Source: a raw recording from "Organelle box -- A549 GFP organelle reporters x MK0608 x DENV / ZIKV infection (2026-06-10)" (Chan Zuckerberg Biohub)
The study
Live A549 human lung adenocarcinoma cells carrying a GFP organelle marker and an mCherry virus reporter are filmed with or without dengue or Zika virus, and with MK-0608 (an inhibitor of viral genome replication) or its solvent DMSO.

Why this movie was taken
It is one of 16 fields of the Zika plus MK-0608 (30 µM) well; uninfected and DMSO wells are filmed for comparison. Top left: GFP-G3BP1, a stress granule marker (maximum projection, may not span the whole cell depth). Top right: label-free phase, one plane. Bottom left: mCherry reporter pAL17, a Zika translocation sensor; from general knowledge, such sensors are anchored in the endoplasmic reticulum and are designed to enter the nucleus when cut by the viral protease. Bottom right: merge, GFP green, mCherry magenta. Spinning-disk confocal, 0.352 µm per pixel, gamma 0.7, fixed contrast; bright parts can saturate. Only 4 frames, at 0, 6, 12 and 18 h after the first; filming began a few hours after virus was added, dose not given. Cells may move, divide or detach unseen between frames. No bleaching, drift or focus correction was added.

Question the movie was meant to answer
In Zika-exposed cells given MK-0608, do the distributions of G3BP1 and the virus sensor, or the cells' appearance, change over 18 h, and in which cells?

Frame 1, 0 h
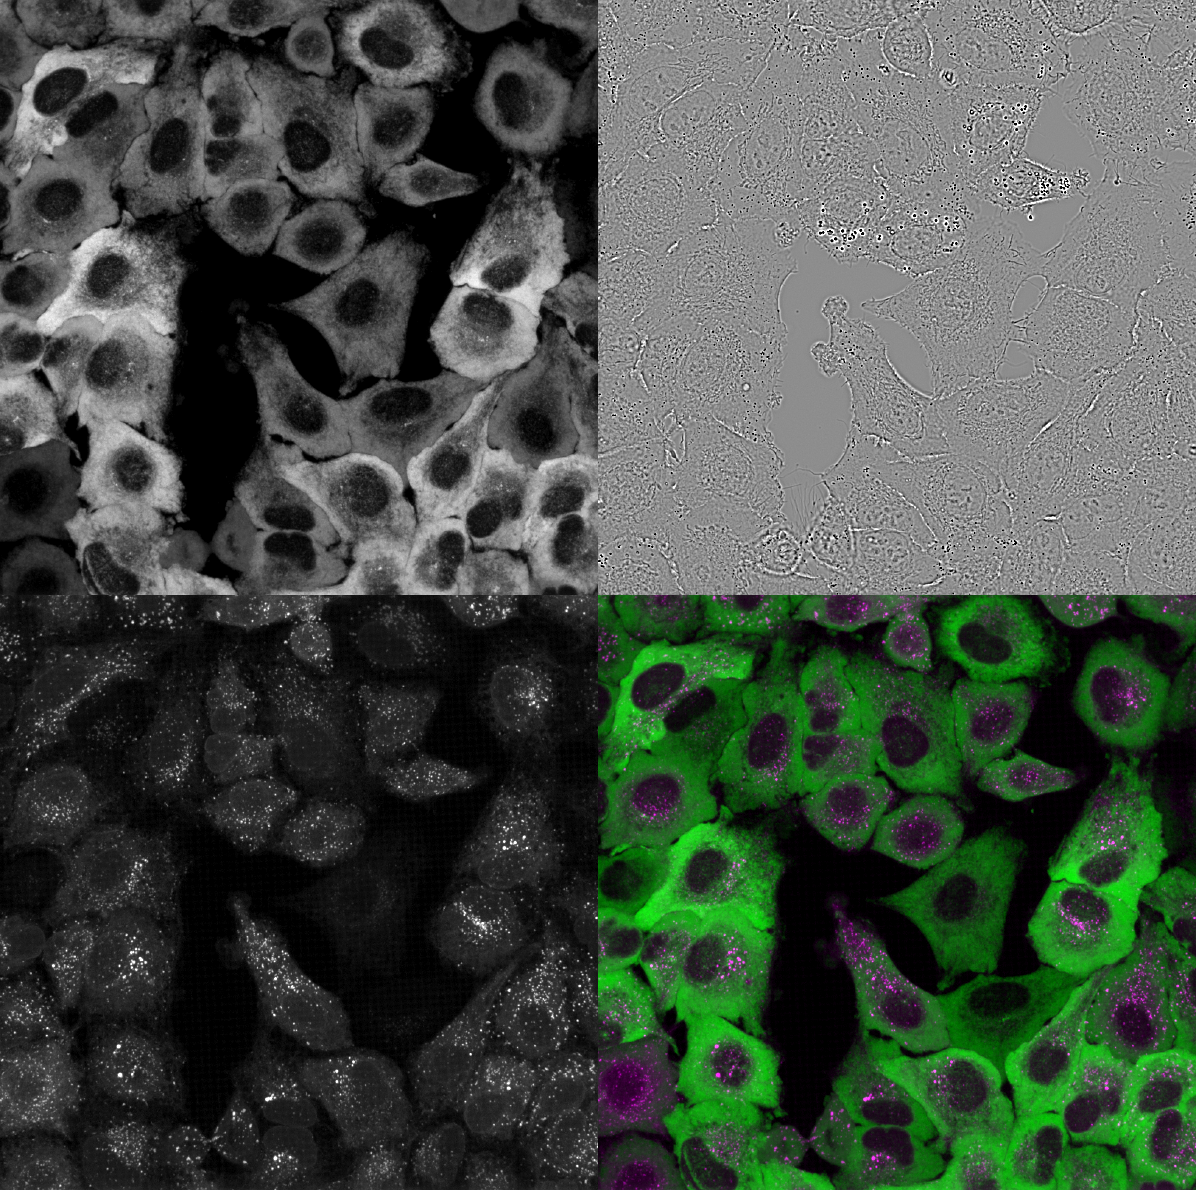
These A549 cells carry reporters for two parts of the virus-host contest. G3BP1 is a cytosolic RNA-binding protein that condenses with stalled mRNAs into stress granules when translation initiation is blocked; other work shows that Zika can suppress this response [PMC6613768]. The sensor should stay outside the nucleus until the viral protease NS2B-NS3 cuts it. MK-0608, a nucleoside analogue, should stop the viral polymerase from copying the genome. Incoming RNA can still be translated, but without amplification little protease should build up, so the test is whether the cells stay quiet over 18 h.

At this point the cells look like uninfected ones. G3BP1 is spread through the cytoplasm and excluded from nuclei, with only fine specks beside some nuclei and no large granules. Its level differs several-fold between cells, probably reflecting expression. Most nuclei are round or oval, but a few are already notched or lobed, as in the uninfected wells. The sensor forms cytoplasmic puncta, often clustered near the nucleus, over a fainter network that rims many nuclei, as an ER-anchored protein should; the puncta may be aggregates or lysosomal deposits. Nuclei carry a faint haze, about as strong as the cytoplasm beside them. Uninfected wells show the same puncta and haze, so neither reports cleavage. The central spread cell has almost no sensor, so it could hardly report infection. Most cells are flat and attached around open gaps, though a few contain many refractile vesicles or droplets and one has a blebbed tip.

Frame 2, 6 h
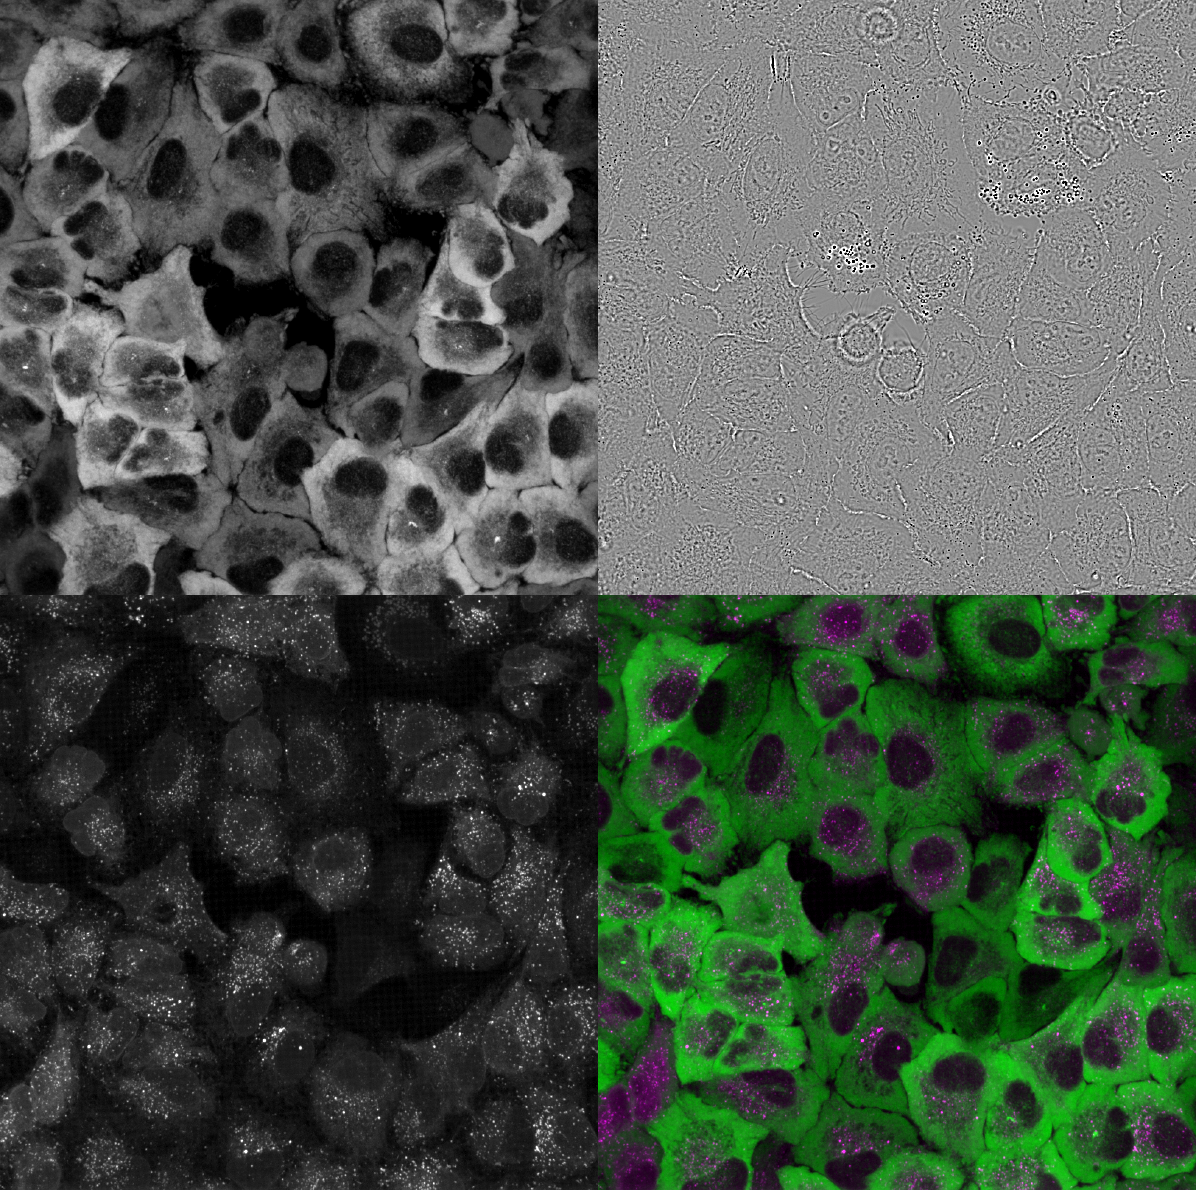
The cells are growing and closing the gaps, with no clear sign of a stress response or productive infection. Neighbours have spread or moved into the central opening, leaving a small remnant. Smaller, paired cells now stand where single G3BP1-rich cells were, and several sensor-poor cells occupy the spread cell's former place, so division between frames is likely. One pointed G3BP1-rich cell at the gap is probably in mitosis although still flat: G3BP1 has entered the space of the missing nucleus, and the sensor is excluded from a small chromatin-sized patch. Lobed nuclei are now common, often in these paired cells. Uninfected A549 wells, with drug or with solvent alone, have many such nuclei too, so this shape needs neither virus nor drug; imperfect nuclear reassembly after mitosis and packing as the layer fills are possible causes.

G3BP1 remains diffuse. Several cells show a compact spot beside the nucleus, a feature also common in uninfected cells and unlike the many scattered granules of translational arrest. The sensor stays mainly punctate; the typical nucleus is only about 1.2 times as bright as the cytoplasm beside it, as in uninfected wells. In the solvent-treated Zika wells, many nuclei have already filled by this time and several cells hold scattered granules. These cells are therefore behind that course, which fits slowed replication. Two rounded cells by the gap could be dividing or detaching.

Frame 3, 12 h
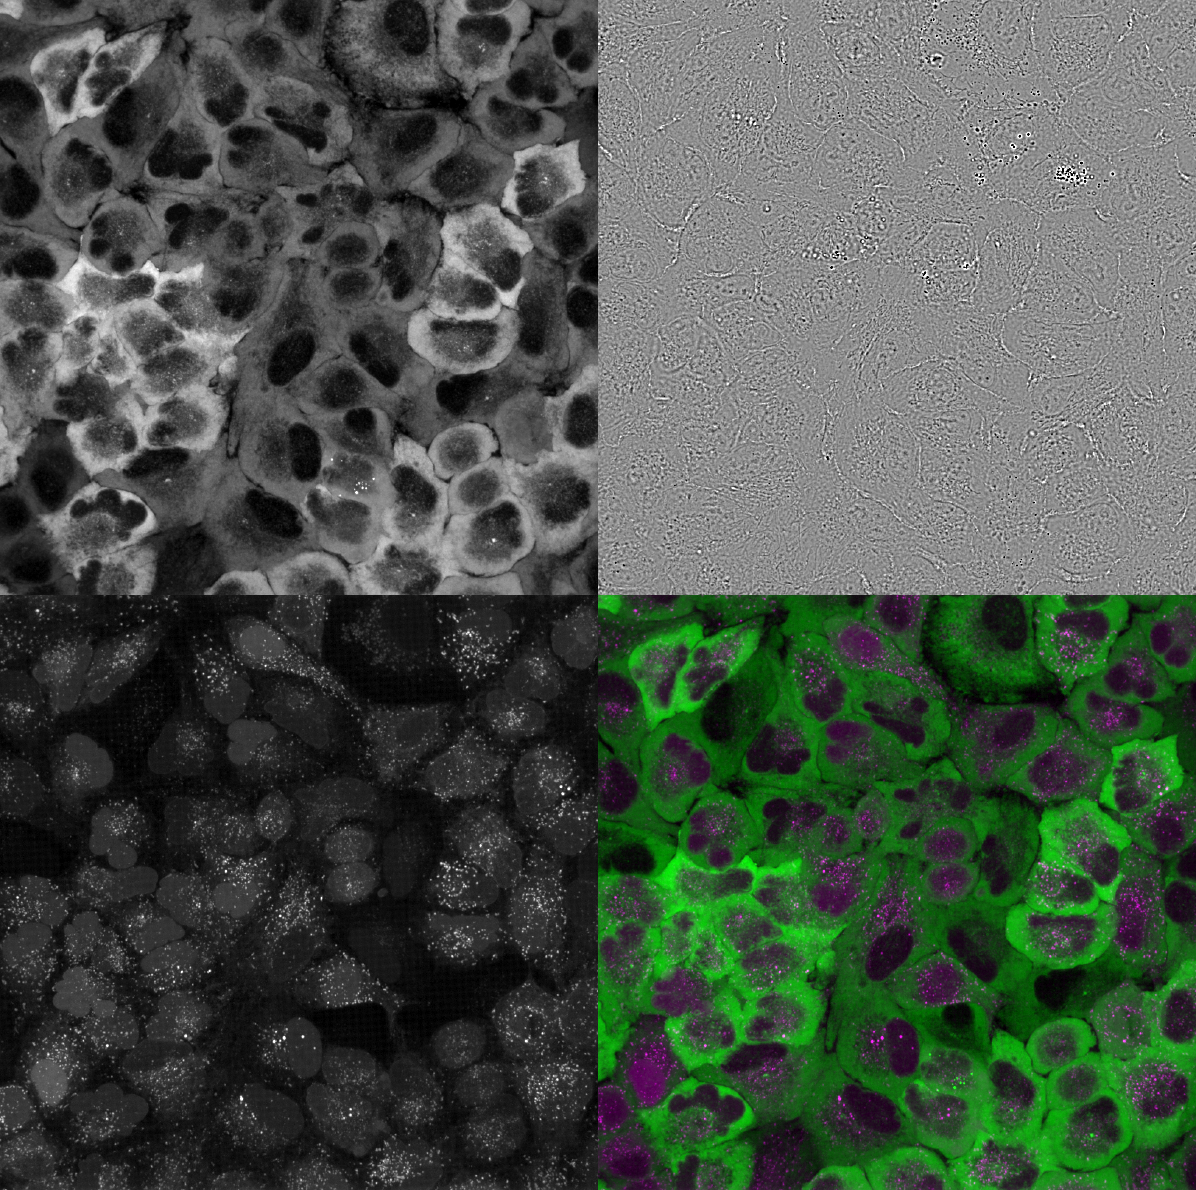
Many cells now look as though they contain active viral protease, despite MK-0608. The sensor fills many nuclei as a smooth signal, most clearly in the crowded G3BP1-rich group and among the smaller cells above the closed gap, while its cytoplasmic puncta persist. About a third of sensor-bearing nuclei are now more than twice as bright as their surrounding cytoplasm, against fewer than one in ten in uninfected wells at the same time, so slow basal release of the nuclear fragment does not explain it. Sensor-poor cells remain uninformative. Cleavage is the best reading, probably from incomplete drug block or genomes copied before the drug acted. The solvent-treated Zika wells are already further along, with roughly 70 to 80 per cent of nuclei filled, so the drug appears to be slowing infection rather than stopping it.

Many nuclei remain lobed, or are curved around a rounded, grainy, G3BP1-poor region. In other work Zika replication membranes gather on one side of the nucleus in A549 cells [PMC13288479], but uninfected cells here have the same lobes and perinuclear regions, so neither can be taken as a sign of infection.

G3BP1 stays mostly diffuse. Only one cell has gathered a cluster of bright granules, consistent with local translational arrest, whereas many cells in the solvent-treated Zika wells hold granules by now. The cells have sealed the gap, and the monolayer shows no widespread death.

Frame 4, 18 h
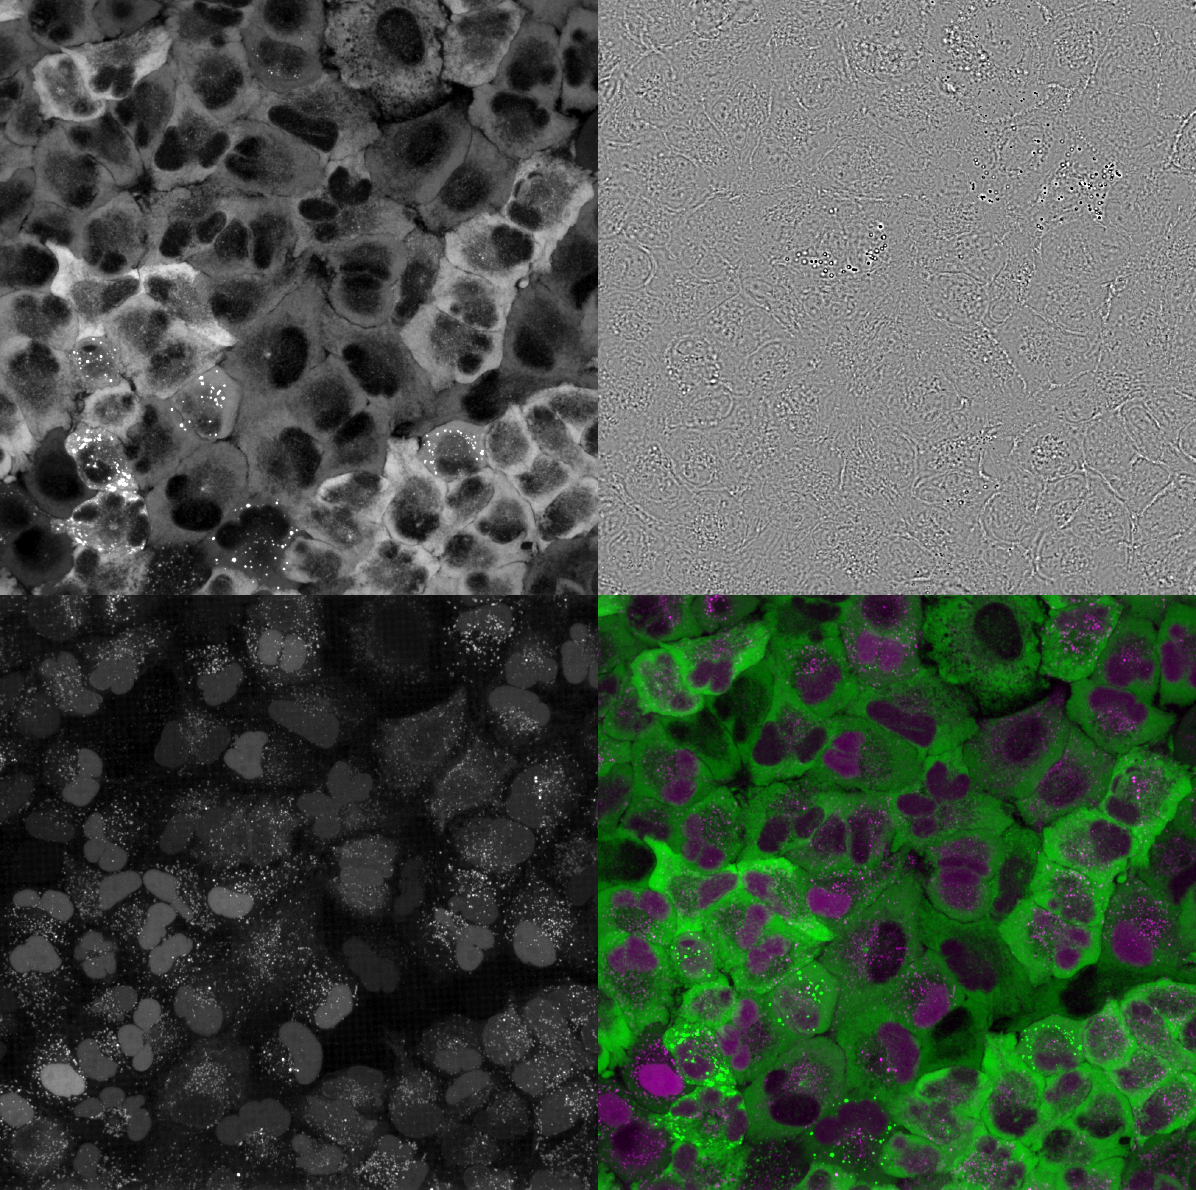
A minority of cells have now mounted a strong stress response, while the sensor has moved further into nuclei across the field. About seven or eight cells, mostly in and around the crowded G3BP1-rich group, have condensed G3BP1 into scattered bright granules. In a G3BP1-poor cell at the lower edge, little diffuse G3BP1 remains between them. This suggests stalled translation, probably through PKR sensing viral double-stranded RNA or through ER stress; the finest specks could instead be the small G3BP1 bodies that RNase L produces [PMC7008361]. Uninfected cells given the same drug form no such granules even when confluent, which argues against drug or crowding stress.

The typical nucleus is now about 2.4 times as bright as its surrounding cytoplasm in the sensor signal, against about 1.2 in uninfected wells. Diffuse cytoplasmic sensor has fallen while the field's total has barely changed since 12 h, so the sensor is mainly changing place, as cleavage predicts. The solvent-treated Zika wells go further: nuclei fill more strongly, more cells hold granules and some build a bright perinuclear G3BP1 mass, absent here.

Most granule-bearing cells that can be judged have sensor-filled nuclei, but most sensor-positive cells keep G3BP1 diffuse, including the G3BP1-poor cell whose nucleus holds most sensor. Infection may therefore be needed for granules but not sufficient. Viral suppression would fit, but granules can form and dissolve unseen within six hours. The monolayer remains confluent, without widespread death.

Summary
Zika RNA is translated at the ER, where NS2B-NS3 protease would release the sensor's nuclear fragment. Double-stranded viral RNA can activate PKR, stalling translation and condensing G3BP1 into stress granules. MK-0608 should limit both by blocking genome copying.

At 0 h, G3BP1 was diffuse and the sensor formed puncta over a faint network with a basal nuclear haze, as in uninfected wells. By 6 h, cells had spread and probably divided, nearly closing the gap, and nuclear sensor was still near the uninfected level. By 12 h, the sensor filled about a third of nuclei and one cell contained a granule cluster. By 18 h, about 60 per cent of nuclei were more than twice as bright as their cytoplasm, and seven or eight cells had scattered G3BP1 granules. Uninfected wells stayed below 10 per cent and formed no granules. Protease activity despite the drug is therefore the likeliest explanation, although protease and viral RNA were not measured directly. The monolayer stayed confluent, without widespread death.

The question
Yes: both distributions changed, and the control wells point to infection as the cause. The sensor shifted into nuclei in many cells across the field at 12 h and more strongly at 18 h; sensor-poor cells cannot be judged. G3BP1 stayed diffuse in most cells, forming scattered granules in one cell at 12 h and seven or eight at 18 h, mostly in or near the crowded G3BP1-rich group. The layer became crowded and more nuclei looked lobed or indented, but uninfected wells contain the same nuclei, so shape does not report infection here. Two solvent-treated Zika fields already had many sensor-filled nuclei and several granule-bearing cells at 6 h, and many more by 12 h. MK-0608 thus appears to delay the response by about six hours and to reduce it, without abolishing it. A second drug-treated field agrees, but each condition is a single well.

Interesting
1. The drug looks like a brake rather than a block. Nuclear filling at 12 h and 18 h under MK-0608 roughly resembles the solvent wells at 6 h and 12 h. In Vero cells the same compound worked if added before viral RNA synthesis began, about 10 h after infection [PMC4862633], so genomes copied early or incomplete inhibition could both explain the leak. Moderate confidence. Test with several doses, addition times and viral RNA counts in replicate wells.

2. Granules appear mostly in sensor-positive cells, but most such cells lack them. At 18 h the brightest sensor nucleus, already filled at 12 h, belongs to a granule-free cell beside granule-rich neighbours. This could mean viral suppression of granules, variable sensing or missed brief episodes. Low confidence about cause. Test with dsRNA and phospho-PKR staining, PKR and RNase L knockouts and frames every 10–15 minutes.

3. Sensor puncta persist while nuclei fill and the diffuse cytoplasmic signal falls, suggesting a pool the protease cannot reach, perhaps mCherry in lysosomes. Uninfected cells have them too, so they are not made by infection. High confidence in persistence, low in identity. Test with LAMP1 and ER markers, and a cleavage-resistant sensor.

